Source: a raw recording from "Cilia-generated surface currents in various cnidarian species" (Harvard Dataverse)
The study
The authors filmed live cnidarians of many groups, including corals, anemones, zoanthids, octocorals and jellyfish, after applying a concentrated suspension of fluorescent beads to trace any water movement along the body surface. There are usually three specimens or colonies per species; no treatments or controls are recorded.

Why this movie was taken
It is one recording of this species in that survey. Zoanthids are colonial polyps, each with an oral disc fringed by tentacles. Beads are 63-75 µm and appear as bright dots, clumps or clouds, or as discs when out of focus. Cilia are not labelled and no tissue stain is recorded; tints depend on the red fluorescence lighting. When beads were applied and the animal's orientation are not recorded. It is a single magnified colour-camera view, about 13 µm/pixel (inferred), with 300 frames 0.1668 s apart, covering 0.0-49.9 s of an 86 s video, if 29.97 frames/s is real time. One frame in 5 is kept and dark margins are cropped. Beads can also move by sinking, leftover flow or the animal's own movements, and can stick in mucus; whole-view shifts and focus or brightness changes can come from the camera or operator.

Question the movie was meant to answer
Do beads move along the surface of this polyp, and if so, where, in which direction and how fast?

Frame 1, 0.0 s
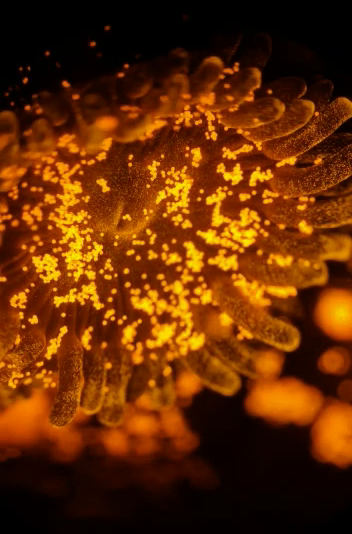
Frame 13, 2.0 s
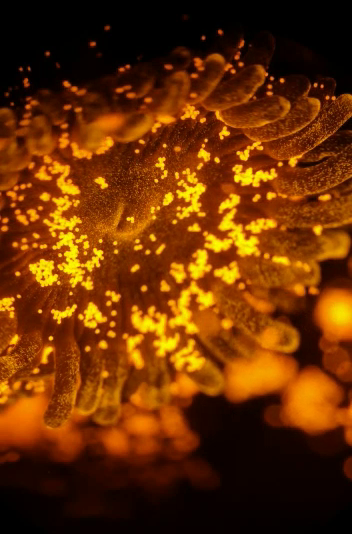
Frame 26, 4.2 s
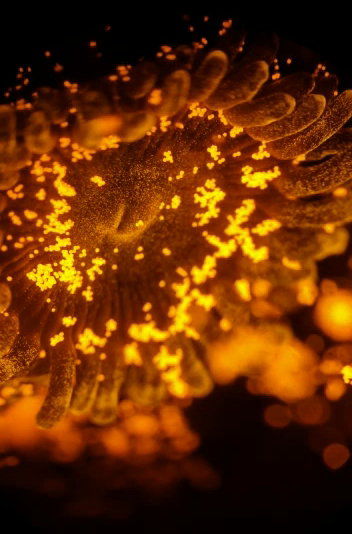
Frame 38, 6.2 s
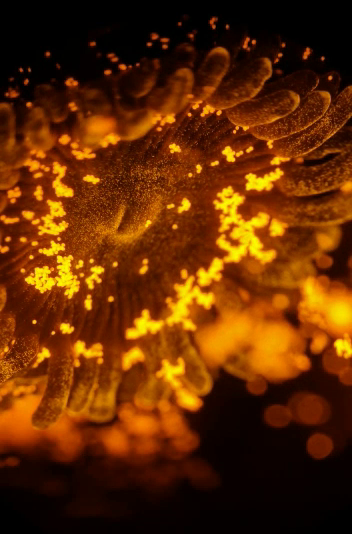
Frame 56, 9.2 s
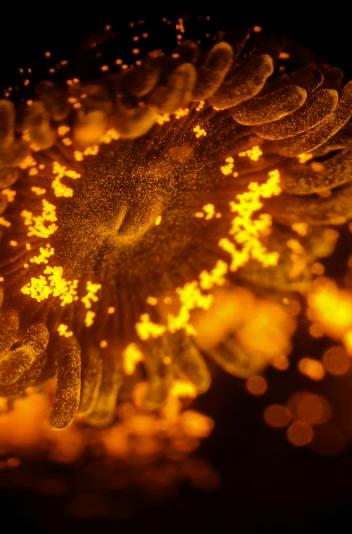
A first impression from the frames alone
Beads condense into branched rafts while the surface that carries them diverges. Seen: many single beads and loose groups at 0.0 s are already fewer, larger clumps by 1.3 s. By 9.2 s the load is mainly branched, chain-like rafts around a bare centre, and several clumps keep their shape as they travel. Inference: a radial outflow should spread neighbours apart, so something must gather or bind them. Transport slowing toward the rim would compress the load, and mucus strands or bead stickiness would lock it into open branches. If clumping begins on the open disc before the rim jam, the disc is packaging particles, not just moving them, and the rafts then behave as units at the fringe. Much of the early clumping may instead be a leftover of bead application.

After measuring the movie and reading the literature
Beads clump together on an outward-moving polyp surface
In two recordings of two polyps, loose tracer beads swept outward from the mouth merged into fewer, larger clumps more than the broadly smoothed flow would produce, but whether they are glued by mucus, by the beads themselves, or mostly just collide was not tested.

No inert surface, arrested cilia or mucus stain exists in these movies, so the cause of bead cohesion is untested. What can be counted is the clumping itself.

A zoanthid polyp carries 63-75 um beads outward across its oral disc. In the main movie, bead objects on the lower and right disc fall from 91 to 44 in 4.2 s, while bead area falls only by a quarter. Three local-contrast thresholds agree, and the left disc behaves similarly. One of three other movies, from specimen #2, repeats it. Specimen #1 does not: its objects fall with its bead area. The fourth movie begins with rafts. The count is therefore 2 of 4 movies, 2 of 3 specimens.

The first reader's premise is half right. The flow spreads strongly only within about 70 px of the mouth; farther out, radial slowing cancels and then reverses the spreading. About a quarter of contacts still occur where the flow diverges. One patch grew 1.45-fold in area while its beads drew slightly closer, but only 1 of 5 patches tracked showed this clearly.

Could flow alone do it? Moving the first-frame beads with the broadly smoothed flow leaves 75-81% of objects; adding bead-to-bead speed scatter leaves 61-70%; adding sticking leaves 38-41%. Observed: 45-53%. Specimen #2 gives the same order. A finer flow field narrows the gap: 57-61% by flow alone in main, and scatter nearly suffices in specimen #2. That field is fitted partly to clumps moving together, so it is not a clean null, but it lowers confidence in adhesion. Object size in main and single-bead counts also fit perfect sticking poorly. On the other side, most touching pairs in these two movies stay together for 3 s or more and separate at 57-74% of the predicted rate. Imperfect sticking remains the best fit, at about 60%.

Projection could contribute, since the rim curves away and heights overlap; the effect inside r<100 px, with more bead loss, argues against rim foreshortening alone.

The glue could be mucus, residual bead stickiness or close-range hydrodynamics. Beads were Tween-80 coated, then washed repeatedly. Coral mucus can bind particles unseen.

The source paper reports outward currents and flow maps, and no clumping in the passages read. The nearest paper opened, PMC8795188, reports microplastics trapped in coral mucus strains over hours. What is new is a count of seconds-scale coarsening set against measured divergence: a modest new case of a known kind, and a caution that beads here are not independent tracers.

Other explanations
(a) Flow alone, including small-scale convergence and radial slowing, with no cohesion: about 30%. For: finer flow field gives 0.57-0.61 of objects in main and scatter 0.66-0.71 in specimen #2; net divergence is zero or negative beyond 70 px. Against: observed 0.44-0.45 in main is lower still, and the finer field is fitted to beads already moving as clumps.
(b) Glue is animal mucus versus (c) bead-bead stickiness: not separable here. Mucus: beads were released into surface water or mucus; coral mucus can bind particles unseen. Stickiness: a separate clump lies off the polyp in specimen #2 from frame 1. Against stickiness: Tween-80 coating, weakened by repeated washing. Close-range hydrodynamic coupling could also slow separation without glue.
(d) Medium-range attraction or contraction: about 5%. Relative approach beyond flow prediction is -0.05 to -0.16 px/s with no short-range rise; 3 of 5 patches expand clearly, 1 shrinks.
(e) Imaging artefact: about 5%. Thresholds agree, camera nearly still, gaps close by eye. Oblique view can foreshorten the curved rim and make beads appear to merge; the effect persists inside r<100 px, which argues against this as the whole cause. The view is two-dimensional, so overlap at different heights is not excluded. Keeping 1 frame in 5 affects link quality, not the object counts.
(f) Leftovers of bead application set the initial loose groups and may add residual water motion; they cannot be removed by analysis.

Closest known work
Nearest: PMC8795188 (opened, passages): the coral Stylophora pistillata traps sediment and microplastic in mucus strains that slough off. Same: particles bound into units and cleared. Differs: visible mucus, hours, branching coral, no flow field or cluster kinetics.
PMC13111671 (opened): same species, beads and dataset; outward currents and FTLE, no clumping passage found.
PMC4740404 (opened, passages): Lophelia pertusa string- and sheath-like structures binding particles, connecting mucus not visible even by holography. Differs: no ciliary transport or divergence measured.
PMC5040398 (opened, passages): mucus and cilia in Acropora embryos and larvae; mentions mucous sheets on Porites. Differs: life stage, no transport clustering.
PMC13319206 (opened, passages): ciliary flow on black corals; no aggregation in passages read.
PMC8620232: search abstract only, mucus threads clear particles in pig airway.
Left as new: a count of bead coarsening within seconds on a zoanthid disc, set against its measured divergence.

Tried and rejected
Nearest-neighbour bead counts and 7 px linked clusters as main measures: detection fails inside clumps; their results are still reported above because they oppose full sticking. Fixed-intensity masks: inflated by brightening. Short-range attraction: no distance-dependent signal. Collective contraction: not general. Specimen #1 pair statistics (noisy), group tracking (few survivors) and object counts (fall with area): no support. General slower-clump rule: dropped, specimen #1 disagrees for singles and small groups.

